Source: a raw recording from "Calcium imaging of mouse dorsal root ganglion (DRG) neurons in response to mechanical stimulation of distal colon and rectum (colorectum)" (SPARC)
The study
The authors image whole dorsal root ganglia (DRGs) still connected to the colorectum ex vivo, in warm Krebs solution, to characterise how colorectal sensory neurons respond to mechanical and chemical stimuli and where they lie in thoracolumbar and lumbosacral ganglia.

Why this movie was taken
It is one of many recordings across ganglia, mice and stimuli; nobody chose it for what it shows, and it may be uneventful. It shows the T13 DRG of mouse 20200403 (female, 16 weeks, zymosan group). VGLUT2 sensory neurons express the calcium sensor GCaMP6f (brighter when calcium rises); widefield. The stimulus, read from the file name, is probably graded colorectal distension (steps from 15 to 60 mmHg); onset times are not recorded. Only a small share of a ganglion's neurons serve the colon. Top: fluorescence as deposited, reduced in size. Bottom: same field, aligned, each spot's rise over its baseline relative to its surroundings (black none, white 4%), lightly smoothed in space and time; it hides field-wide changes, and focus shifts, movement or debris can light it up. 175 frames, 0 to 34.8 s, one kept in 12, so brief events can be missed. Scale not recorded.

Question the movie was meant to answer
Do any neurons in this ganglion change their calcium signal during the recording, and if so where and when?

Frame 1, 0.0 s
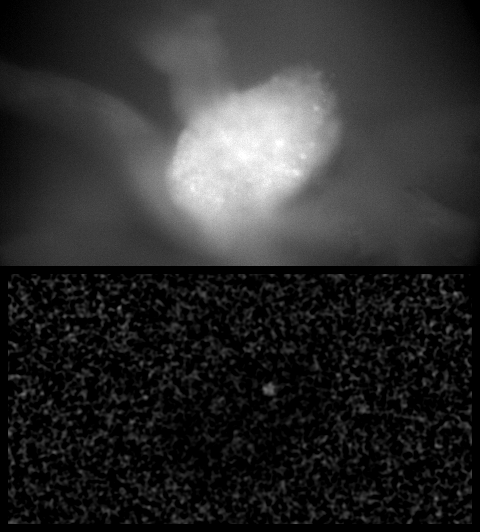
This T13 dorsal root ganglion holds the cell bodies of sensory neurons, each sending one axon branch to peripheral tissue and another to the spinal cord. The dimmer, out-of-focus bands joining the ganglion are probably its nerve and root. Only a minority of its neurons innervate the colon. In such afferents, stretch of the gut wall opens mechanically gated channels at the endings and triggers action potentials. When these spikes reach the soma, voltage-gated calcium channels open, calcium binds GCaMP6f and fluorescence rises, then falls over hundreds of milliseconds to seconds as calcium is cleared. Distension, the likely stimulus, would test which neurons respond and at what pressure; zymosan is commonly used to inflame and sensitise the colon.

At the start the ganglion is mostly quiet. Its packed VGLUT2 neurons glow with resting GCaMP6f fluorescence, and the brighter somata may simply express more sensor or hold more resting calcium. One soma-sized spot, between the ganglion's middle and its nearest edge and about three soma widths inside that edge, already stands modestly above its baseline. It is probably one neuron with raised calcium, either spontaneously active or recovering from activity before recording began. A single frame cannot separate that from bleaching or a focus shift, nor tie it to the colon.

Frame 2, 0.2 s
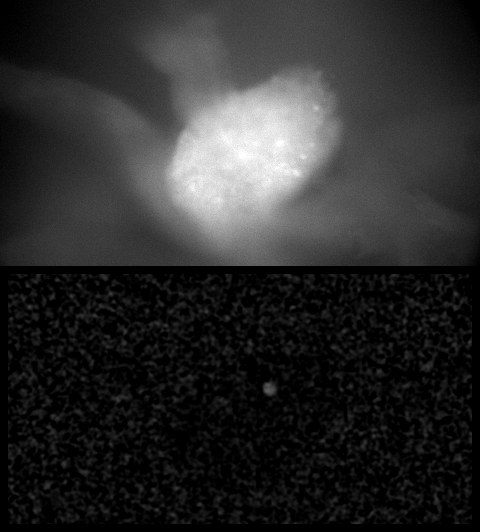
The same single neuron still holds its raised calcium 0.2 s on, while no other soma in the ganglion rises above the flicker. Its GCaMP6f signal keeps its place and about the same strength and now fills a compact, rounded, soma-sized area. That favours one cell body over noise or drifting debris, and a focus shift or tissue movement would more likely have lit the edges of many somata together. The cleaner outline comes with a drop in noise across the whole field, so it is not evidence that calcium climbed further.

A plateau this short fits either continued firing or slow clearance after earlier spikes, because GCaMP6f and somatic calcium typically decay over longer than 0.2 s. Nothing yet links the cell to distension.

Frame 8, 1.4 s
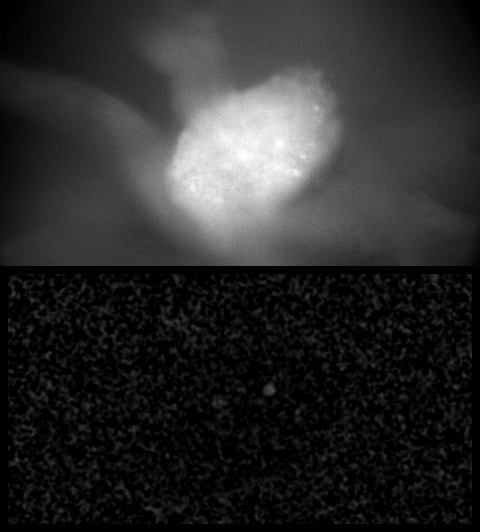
The first neuron still holds raised calcium 1.4 s into the recording, about a fifth weaker than at 0.2 s and nearly level since 0.4 s. In a similar mouse preparation, somatic GCaMP6f usually returned to baseline within 1 to 2 s of a spike (PMC6513768). A plateau therefore favours low-rate ongoing firing over the tail of a brief burst, although slow clearance of a large calcium load by pumps and mitochondria could also hold the signal up. Faster local bleaching or a slow focus drift could give a gentle fall, but less easily a plateau.

No second cell convincingly joins in. About four soma widths away, toward the side where the dim nerve-like bands meet the ganglion, a faint, blurred patch is barely above the flicker and was already there in the first frames. Since it shows no onset of its own, slow bleaching or uneven, out-of-focus tissue explains it at least as well as a deeper neuron with slightly raised calcium. The other neurons remain quiet, with no sign of a ganglion-wide response or of distension beginning.

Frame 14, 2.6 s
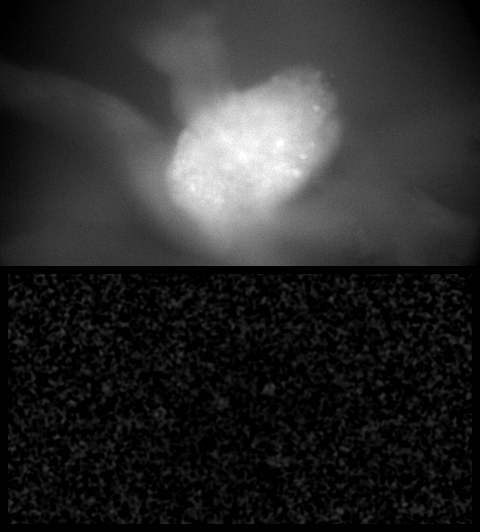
The first neuron is slowly losing its raised calcium: its GCaMP6f signal slips from 1.4 s and by 2.6 s is about half its strength at 0.2 s, still roughly twice the flicker. No clear fresh step upward interrupts the fall. Because somatic GCaMP6f normally recovers within 1 to 2 s once spiking stops, a decline this drawn out suggests firing that is thinning out rather than one that ended before recording began. Slow mitochondrial release of stored calcium could also stretch it, and local bleaching or focus drift remains possible, since the rise itself was never seen.

The fainter patch stays in place, broad and weak, without a clear rise or fall, which fits uneven or slowly bleaching tissue better than a cell responding. At 2.4 to 2.6 s another very faint, broad patch appears at the ganglion's margin on the side away from the nerve-like bands. It may be a deep, blurred neuron or cluster with a small calcium rise, but it is barely above the flicker. Nothing here signals the start of an effective distension.

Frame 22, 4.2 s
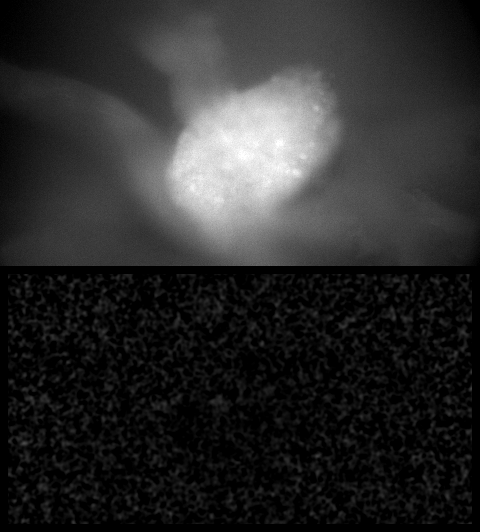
The first neuron now returns to rest, and it does so in two stages. Its GCaMP6f signal holds a low plateau from 2.6 to about 3.8 s, then drops to near the flicker by 4.2 s. The final drop is about as fast as somatic GCaMP6f normally clears, so the plateau before it most likely reflects sparse spikes that kept topping up the calcium, with pumps and uptake completing the recovery once they stopped. Bleaching would not hold level and then fall this quickly.

The faint patch on the nerve-like side persists unchanged and outlasts the first neuron's signal. It therefore is not light scattered from that cell, but its steadiness points to uneven, slowly fading tissue rather than a firing neuron. The very faint margin patch on the opposite side also lingers weakly from about 2.4 s to 4.2 s. A deep neuron or small cluster with slightly raised calcium could give it, though it is too weak to call a response. No other neuron clearly responds, so there is still no sign of a distension response.

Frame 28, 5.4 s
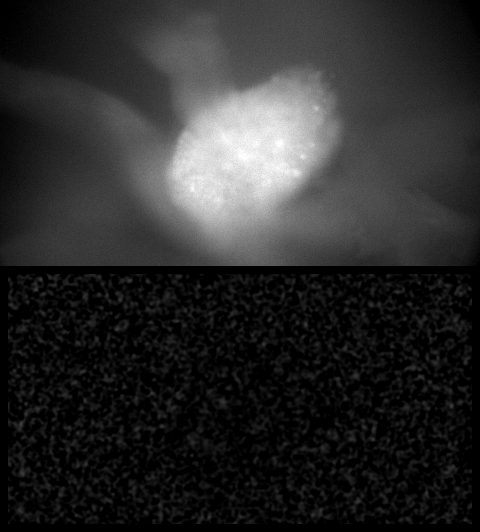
The ganglion stays essentially at rest through 5.4 s: no neuron shows a calcium rise clearly above the flicker, and the first neuron does not reactivate. Its silence means there is still no repeated burst to suggest rhythmic spontaneous firing.

The patch on the nerve-like side flickers in strength around its usual faint level, which noise over slightly uneven, blurred tissue explains without any firing. The margin patch fades back toward the flicker. Another very faint, diffuse patch appears at 5.2 to 5.4 s in the broad end of the ganglion, a few soma widths away. It is too weak and brief to count as a response, though if it sharpens to soma size and climbs, it could be the start of one. The ganglion has also kept still since the start, so nothing mechanical suggests that the gut has yet been inflated; distension has either not begun or has not yet detectably recruited neurons here.

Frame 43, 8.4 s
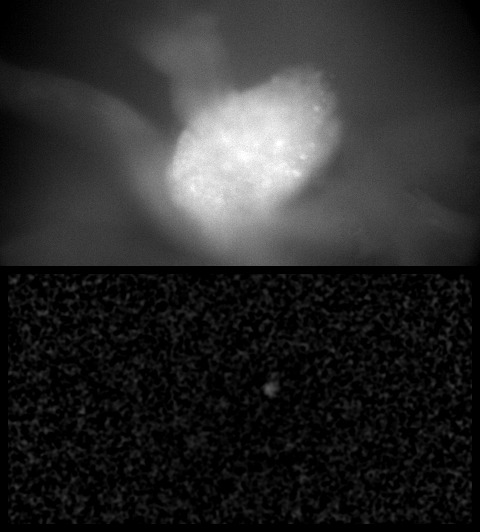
The neuron that was recovering at the start fires again, and it does so just as the first distension step has probably begun. The whole ganglion shifts by a few per cent of a soma width between 6.6 and 7.2 s and then holds its new position. In two other distension recordings of this ganglion the tissue makes four such shifts, each held for about 5 s, whereas two shear-flow recordings lack that pattern; the shift probably marks the colon being inflated and tugging on the preparation. The soma, at the same place as before, is silent at 7.4 s, above the flicker by 7.8 s and clearly brighter at 8.4 s. Voltage-gated channels are probably admitting calcium with each spike faster than pumps remove it, and a climb lasting over 0.6 s suggests several spikes.

An onset about a second after the shift would suit a stretch-driven afferent. However, the cell was already active before any shift, so a spontaneous bout that happens to fall here remains possible. The shift is over before the soma brightens, so movement does not explain the rise.

The patch in the broad end swells slightly from about 5.2 s to 7.6 s and is weakening by 8.2 s. Since it began before the shift and stays diffuse, it is not a clear response.

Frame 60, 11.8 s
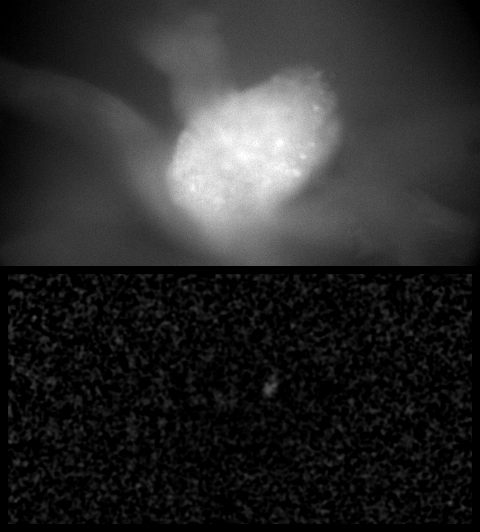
The active neuron reaches its highest calcium so far at 9.0 to 9.2 s and then fires again before recovering. Its GCaMP6f signal falls to about 60% of the peak by 10.2 s, climbs back to about 75% at 10.6 s and eases to just over half by 11.8 s. The second climb needs new calcium entry, so at least two clusters of spikes occur within this bout, and the slow overall decline is not clearance alone. The cell's rise, about 2.4% above its surroundings at the peak, is probably understated because out-of-focus light from neighbouring neurons dilutes it in widefield.

The tissue holds its shifted position until about 11.4 s and then moves back, as expected if a pressure step of nearly 5 s was held and released. Both spike clusters fall inside that step, with the largest response near its start, as in a partly adapting stretch-sensitive afferent. A spontaneous bout is still possible, perhaps favoured by zymosan sensitisation. No other soma joins in, so the probable first step has recruited at most this one cell detectably.

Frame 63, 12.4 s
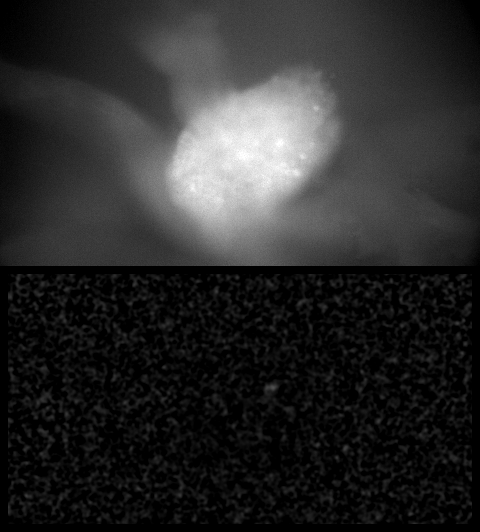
The active neuron continues to recover, and its calcium is now falling toward rest. Its GCaMP6f signal is moderate at 11.8 and 12.0 s, then weaker by 12.2 and 12.4 s, though still above the flicker, with no new upward step. The fall continues after the tissue moved back near 11.4 s, so it may reflect stretch-evoked firing dying away once the probable pressure step ended. From the second climb at 10.6 s the signal has roughly halved in 1.8 s. That is somewhat slower than recovery from single spikes in other DRG somata, where 1 to 2 s suffices, so a few late spikes or slow mitochondrial release of calcium may be stretching it.

The visible patch also shrinks, probably because the dimmer parts of the soma sink into the noise first, rather than because calcium is retreating to one side of the cell. No other neuron rises, so there is still no group response.

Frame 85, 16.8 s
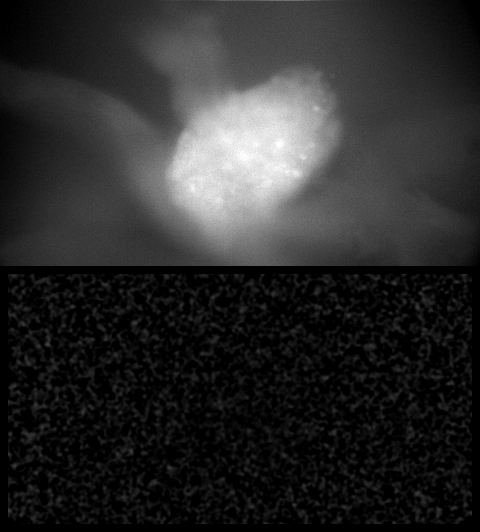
The active neuron returns to rest, but only after one last weak bout. Its GCaMP6f signal fades almost to the flicker by 13.8 s, rises again modestly between 14.2 and 15.0 s in the same place, and is gone by 15.6 s. The small rise suggests a few more spikes, so the 6 s from peak to silence is a series of dwindling bouts rather than one slow clearance; the final drop takes well under a second.

The tissue makes a second shift at about 13.2 to 13.6 s, larger than the first, and is still holding it at 16.8 s. This probably marks the second distension step, and the weak bout begins about a second after it. If the pressure was raised, as graded distension implies, the cell responded less to the stronger step and stopped while it was held. Slowly adapting colonic afferents would keep firing; some thoracolumbar ones, the mesenteric afferents, often adapt rapidly to distension (PMC6288476), and a spontaneously active cell winding down would look the same. No other neuron shows a detectable rise, so distension has still not recruited a group.

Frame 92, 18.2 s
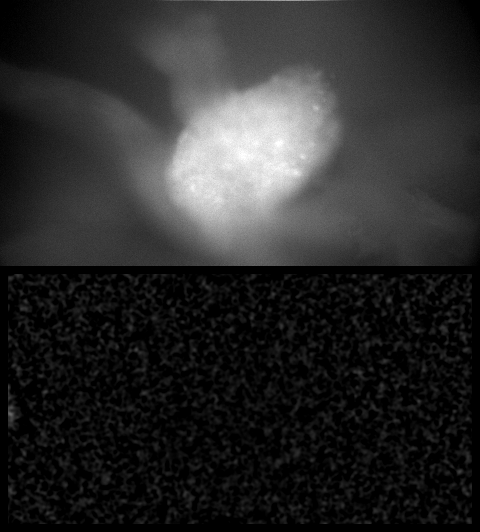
The ganglion's neurons stay at rest from 16.8 to 18.2 s, with no soma clearly rising above the flicker, although the second distension step was probably still being held until the tissue moved back at about 18.0 s. The previously active neuron has now been silent for nearly 3 s. Its earlier quiet gap lasted about 3 s, so this pause is too short to show that its intermittent firing has ended.

The only new signal, at 18.2 s, lies at the far margin of the field, well outside the ganglion and beside the dim nerve-like tissue, where no sensory cell bodies are expected. It appears within 0.2 s of the tissue moving back, and other recordings of this ganglion show brief signals at the same field margin when the tissue shifts back. It is therefore almost certainly movement at the edge of the preparation, not calcium. Its value is as a marker: the gut has probably just been released from pressure, and no neuron fires detectably at that release.

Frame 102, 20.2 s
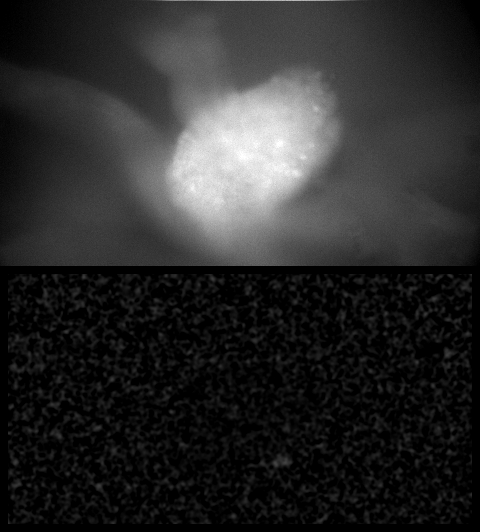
A second site may be starting to fire, at the ganglion's margin on the side away from the nerve-like bands, where a very faint patch flickered at about 3 to 4 s. Its GCaMP6f signal emerges from the flicker around 18.4 to 18.8 s and strengthens slowly in the same place to 20.2 s, reaching a weak, blurred patch. A ramp over nearly 2 s would fit calcium building up during low-rate spiking in a deep neuron or small cluster. The position does not match the earlier cell, which stays silent.

The tissue shifts again at about 19.6 to 19.8 s, probably the third distension step. The patch was already climbing by then and does not jump with the shift, so neither that step nor the movement started it. The ganglion's edge is steep in brightness, but the rest of the rim does not light up. The signal at the far margin of the field vanishes by 18.8 s, as expected of movement. With only one weak candidate, distension still has no clear group response.

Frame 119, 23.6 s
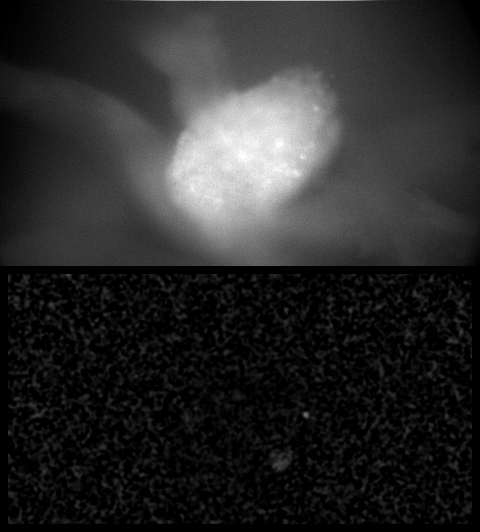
A small neuron near the ganglion's flank, on the side away from the nerve-like bands, begins to fire. A faint signal appears at its position at 22.2 s, nearly vanishes by 23.0 s, and returns as a compact bright spot at 23.6 s. So quick a rise would fit one spike or a short burst in a neuron close to the focal plane; its spot is about half as wide as the earlier cell's. It lies well to one side of that cell, so it is a different neuron.

The margin patch noted at 20.2 s persists throughout, dips slightly around 22.4 to 23.2 s, then becomes stronger and rounder by 23.6 s. Its persistence makes noise unlikely. It is much wider than the new spot, so it is more likely a deep, blurred neuron or a small cluster than one sharply imaged soma.

Both sites are active while the tissue holds steady in the probable third distension step, so movement does not explain them. Recruitment at higher pressure is plausible, but the flank cell starts more than 2 s into the step and the margin patch started before it, so neither onset is tied to the inflation itself.

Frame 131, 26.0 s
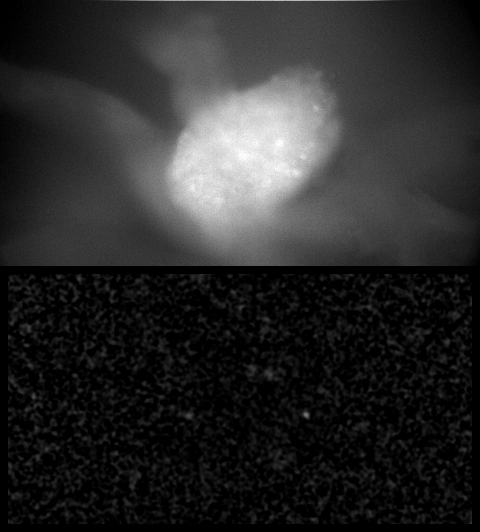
The flank neuron now fires in repeated short bursts. Its GCaMP6f signal peaks at 23.6 s, falls to the flicker by 24.2 s, peaks higher at 24.8 s, decays until 25.6 s and peaks again at 26.0 s, a rhythm of about 1.2 s. In a similar preparation single spikes gave transients of about this size, lasting 1 to 2 s (PMC6513768), so each peak may be one or a few spikes. The first burst came while the tissue was still and the second decayed while it was still, so movement does not explain them, although the second began as the tissue shifted back at about 24.4 s, probably the end of the third distension step.

The margin patch fades from 24.0 s to about half its strength by 25.0 s and then lingers weakly. Another cell, near the edge on the nerve-like side, becomes weakly active: it emerges around 24.2 s, peaks near 24.8 s and holds to 26.0 s, as low-rate spiking might do. A third begins at 25.6 s, about two soma widths inside the edge and next to the first neuron's position, with a blurred patch beside it by 26.0 s.

Much of this activity falls between pressure steps. It could be after-discharge from the third step or spontaneous firing; it is not simply locked to pressure.

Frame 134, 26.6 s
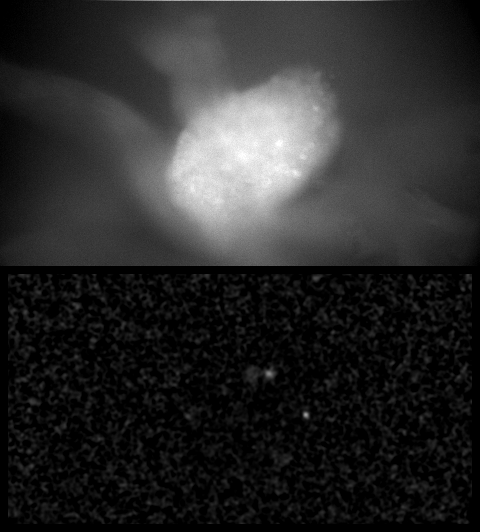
Two neighbouring cells beside the first neuron's position have become active almost together. The compact one, already rising from 25.6 s, climbs throughout as spikes arrive faster than calcium is cleared. The broader, blurred one, probably a deeper neuron, peaks at 26.2 to 26.4 s and fades by 26.6 s. Their different time courses argue against a single source or scattered light.

The tissue shifts again at about 26.0 to 26.2 s, probably the start of the fourth distension step. The blurred cell appears with it, which would suit a brief response to rapid stretch but could also be helped by the movement itself. The compact cell started before the shift, so this step cannot have triggered it, though it may be driving the climb. Inflammation could link such neighbours: in mice with colitis, dye coupling between DRG neurons rose from 0.7% to 12% (PMC4602093); that is untested here.

The flank neuron dips slightly at 26.2 to 26.4 s and brightens again at 26.6 s, starting another burst before the last has cleared. The cell on the nerve-like side weakens. Common drive from the gut is plausible, but distension is not proven for any one cell.

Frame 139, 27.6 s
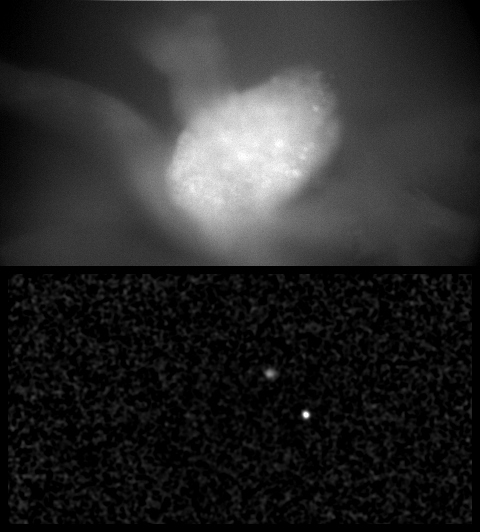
The neuron on the flank is now firing strongly. Its GCaMP6f signal climbs at every step from 26.6 s, reaches the top of the display range by about 27.2 to 27.4 s and stays there at 27.6 s, roughly 5 to 6% above its surroundings. A steady climb over more than half a second probably reflects a spike train admitting calcium faster than the soma clears it, the earlier separate bursts having merged. The cell stays round and fixed in place while the bright somata beside it do not light up and the tissue keeps still, which makes movement a poor explanation.

Of the two neighbours, the blurred one is back near rest by about 27.0 s, while the compact one slows its climb and holds a moderate plateau from 26.8 s, as lower-rate firing or slow clearance would give. All three were brightening or near their peak within the first half second or so of the probable fourth distension step, which is what recruitment of a few afferents at high pressure would look like. Two of them were already active before it, so spontaneous firing or after-discharge is not excluded.

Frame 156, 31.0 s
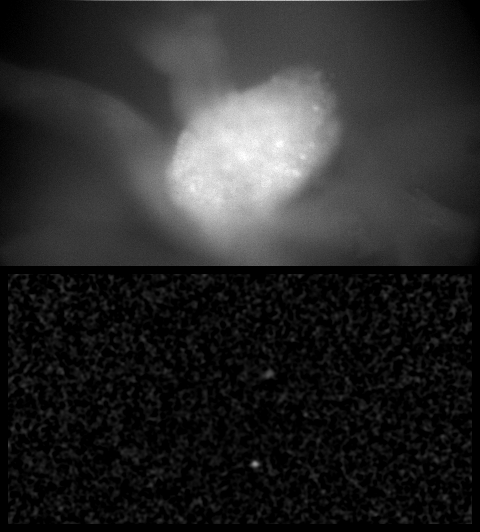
The flank neuron has recovered from its strong bout, and another cell starts to fire. The flank cell's GCaMP6f signal stays high to about 28.0 s, then falls in stages, with small renewed rises at 28.6 s and 29.4 to 29.6 s, before dropping to a trace by 31.0 s. Those rises point to late spikes. The last uninterrupted fall, from 29.6 s, takes little over a second, so clearance itself is quick and the 3 s recovery mostly records firing that is petering out.

The compact neuron resumes its climb, peaks near 28.2 s and declines in steps, with a small rise at 30.4 to 30.6 s, and still holds over 40% of its peak at 31.0 s. Continued sparse firing explains this better than slow clearance.

The tissue holds the probable fourth distension step almost to 31.0 s, so both neurons wind down while pressure is still applied, as adapting afferents would. The new soma-sized signal, in the broad half near the edge, emerges at 30.6 s and is clear by 31.0 s, a quick rise that suggests a burst. It starts just before the tissue moves back, so release of pressure did not trigger it.

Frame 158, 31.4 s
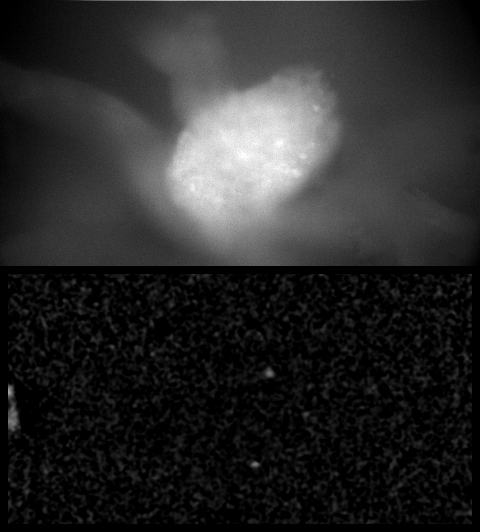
The neuron that appeared just before 31.0 s, near the edge in the broad half of the ganglion, still holds raised calcium. Its persistence in place across three sampled frames makes a noise spike unlikely and supports a short burst. Its GCaMP6f signal is similar at 31.2 s, then weaker and flatter at 31.4 s, so calcium entry has probably slowed. Meanwhile, the compact neuron beside the first cell's position stops declining and brightens modestly by 31.4 s. A few new spikes could do this, which favours continued sparse firing over slow clearance alone.

The tissue moves back at 31.0 to 31.2 s, probably the end of the fourth distension step, and the signal at the far margin of the field returns and strengthens with it. The same pairing occurred at 18.2 s, so that signal marks movement at release, not neuronal calcium. The shift is small and the somata do not blur, and neighbouring somata do not brighten, so movement alone is an unlikely cause of the compact cell's rise. Firing that picks up as pressure falls would not be expected of an afferent tracking stretch alone.

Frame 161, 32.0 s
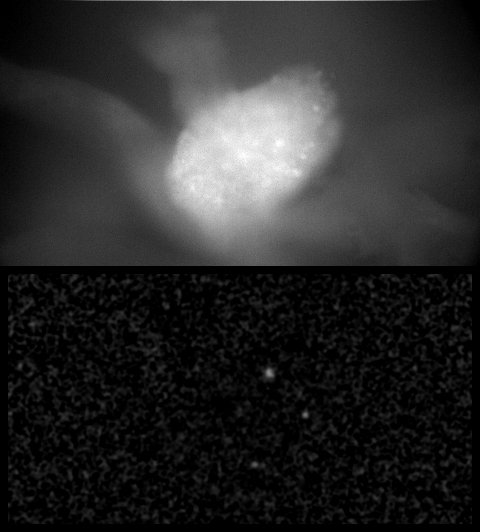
The small neuron on the ganglion's flank becomes active again at the position that fired strongly near 27 s. Its GCaMP6f signal is only a hint at 31.4 s, clear by 31.6 s and then roughly level through 32.0 s, well below its earlier peak, as a brief or low-rate spike train would give. The compact neuron also keeps brightening modestly to 32.0 s, which supports new spikes over slow clearance alone. Both signals hold or grow after the tissue has settled and the disturbance at the far margin of the field has gone, so movement does not explain them.

The neuron in the broad half declines to about half its peak by 31.6 to 32.0 s, as expected when calcium is cleared after a short burst.

The flank and compact cells also overlapped near 27 s, early in the probable fourth distension step. This time they brighten just after that step has ended. If the tissue shifts do mark the pressure steps, stretch alone does not explain both overlaps; after-discharge, a colonic contraction on release or chance could.

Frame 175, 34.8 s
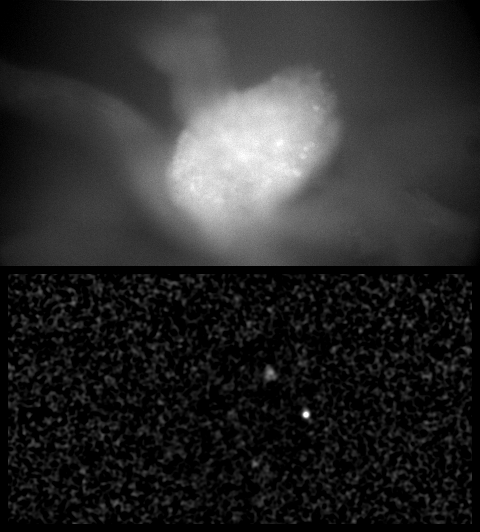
The flank neuron enters a second strong firing bout, so the modest rise at 32.0 s was the lead-in to a larger response. Its GCaMP6f signal stays modest to 32.4 s, climbs steadily from then to a peak near 34.0 s, dips by about a fifth at 34.4 to 34.6 s and is rising again at the end. Spikes probably began arriving faster than the soma could clear calcium, in more than one train; recovery is not seen.

The compact neuron near the first cell's position holds a moderate, slightly rising plateau, which favours sustained low-rate firing. The neuron in the broad half nearly falls silent at 32.6 s, brightens again by 33.2 s and stays moderately raised to the end, at about three quarters of its first peak, probably from further spikes.

These three cells share an active period but not a time course, and the tissue stays at its resting position throughout, so no further distension step seems to be under way. Firing that outlasts the probable last and strongest step could be after-discharge of sensitised afferents, but intermittent spontaneous firing would look the same. Most of the ganglion shows no detectable response.

